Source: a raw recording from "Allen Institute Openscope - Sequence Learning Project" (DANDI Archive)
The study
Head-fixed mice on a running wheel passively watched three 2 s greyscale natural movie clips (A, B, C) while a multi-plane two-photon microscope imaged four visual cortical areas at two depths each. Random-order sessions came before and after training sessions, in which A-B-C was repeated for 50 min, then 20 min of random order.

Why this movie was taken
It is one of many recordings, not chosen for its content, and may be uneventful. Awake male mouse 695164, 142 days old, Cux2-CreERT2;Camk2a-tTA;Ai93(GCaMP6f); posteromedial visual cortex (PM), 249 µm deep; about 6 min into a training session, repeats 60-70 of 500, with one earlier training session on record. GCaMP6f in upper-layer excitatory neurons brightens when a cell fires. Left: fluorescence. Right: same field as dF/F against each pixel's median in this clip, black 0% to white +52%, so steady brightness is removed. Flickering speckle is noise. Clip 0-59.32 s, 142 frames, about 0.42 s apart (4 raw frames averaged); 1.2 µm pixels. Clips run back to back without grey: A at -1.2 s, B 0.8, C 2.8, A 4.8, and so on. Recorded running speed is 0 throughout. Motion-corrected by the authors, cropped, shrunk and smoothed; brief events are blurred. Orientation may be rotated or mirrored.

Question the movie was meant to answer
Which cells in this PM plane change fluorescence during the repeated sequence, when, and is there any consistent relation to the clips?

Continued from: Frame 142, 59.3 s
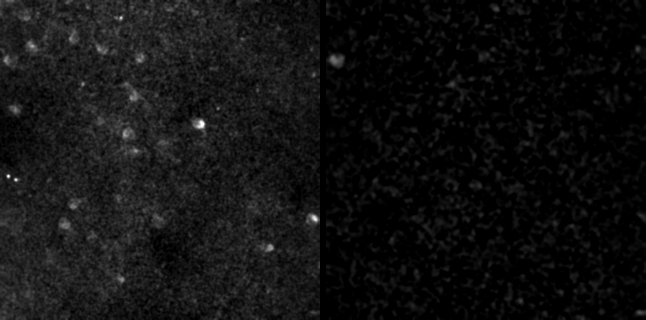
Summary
PM layer 2/3 excitatory neurons fired in sparse, brief bursts, with GCaMP6f reporting the calcium that entered with spikes. Most somata stayed near their medians while the active group kept changing. The central neuron was active at 0.0 s, burst around 1.7 and 7.6 s in B, responded weakly at 19.4 s, gave its most extensive burst at 34.1 s in C, and fired repeatedly from 42.9 to 45.0 s. A second neuron fired mainly in A: at 0.4-0.8, 5.5-6.7, 10.9-12.6, 41.7-42.5, 47.5-48.8 and 53.0-54.7 s. Others took over in between, including a late-B cell at 14.3-16.0 s and one bursting across A-B at 36.6-37.9 s. The plane was almost silent from about 25.2 to 32.8 s. Strong bursts filled dendrites, probably through back-propagating spikes, and the branches cleared before the soma. Running was zero throughout, so locomotion cannot explain these shifts; arousal, gaze, recurrent input or unreliable visual drive could. Silence here is only relative: in this mouse line a single spike was detected just 40% of the time even with high-resolution imaging (PMC8060029).

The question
The movie answers this partly. Most cells show no consistent relation to the clips. The central neuron looked B-related at 1.7 and 7.6 s, but it stayed at its median through other Bs, burst in C at 34.1 s, and has no preferred phase beyond chance. One neuron is an exception. It fired clearly in six of ten As, weakly at the end of a seventh and not in three; its mean signal in A was about twice that in B, where calcium often lingered, and more than four times that in C. This relation to the sequence survives comparison with randomly shifted passes and correction for all cells examined (p about 0.001). It is a preference, not a lock: onset varied, and the cell also fired at 7.6, 39.1 and 50.9 s outside A. In the earlier training session of the same field, three days before, what is evidently the same neuron again had its highest mean in A, but more weakly and inconclusively. A small, dimmer soma brightened clearly only in C (15.6, 22.7 and 34.5 s); it also passes the same test, but on very few events. Nothing here tests learning.

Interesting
1. The A-preferring neuron skipped three As, two of them next to or within the quiet spell. Visual drive may be present on every pass but fail to reach threshold when the network is less excitable. Confidence is moderate for the A preference and low for the cause. Its response on all 500 repeats, and to A in random order, with pupil and gaze, would separate visual tuning from sequence position and state.

2. Dendrites lost calcium before their somata. From 34.1 to 34.9 s the central cell's dendritic fork lost about four fifths of its signal, its unclipped somatic rim a quarter to a half. Higher surface-to-volume ratio speeds calcium decay in fine neocortical processes (PMC2034355, comparing spines with dendrites), which would fit. I am confident of the order, less of the cause. Faster imaging with diameter measurements would test it.

3. The quiet spell at 25.2-32.8 s spanned more than a whole A-B-C cycle. Brain state may gate PM's response to an unchanged stimulus. Confidence is moderate, since single spikes can be missed. Comparing population activity with pupil size, gaze and the simultaneously imaged areas would separate local from shared changes.

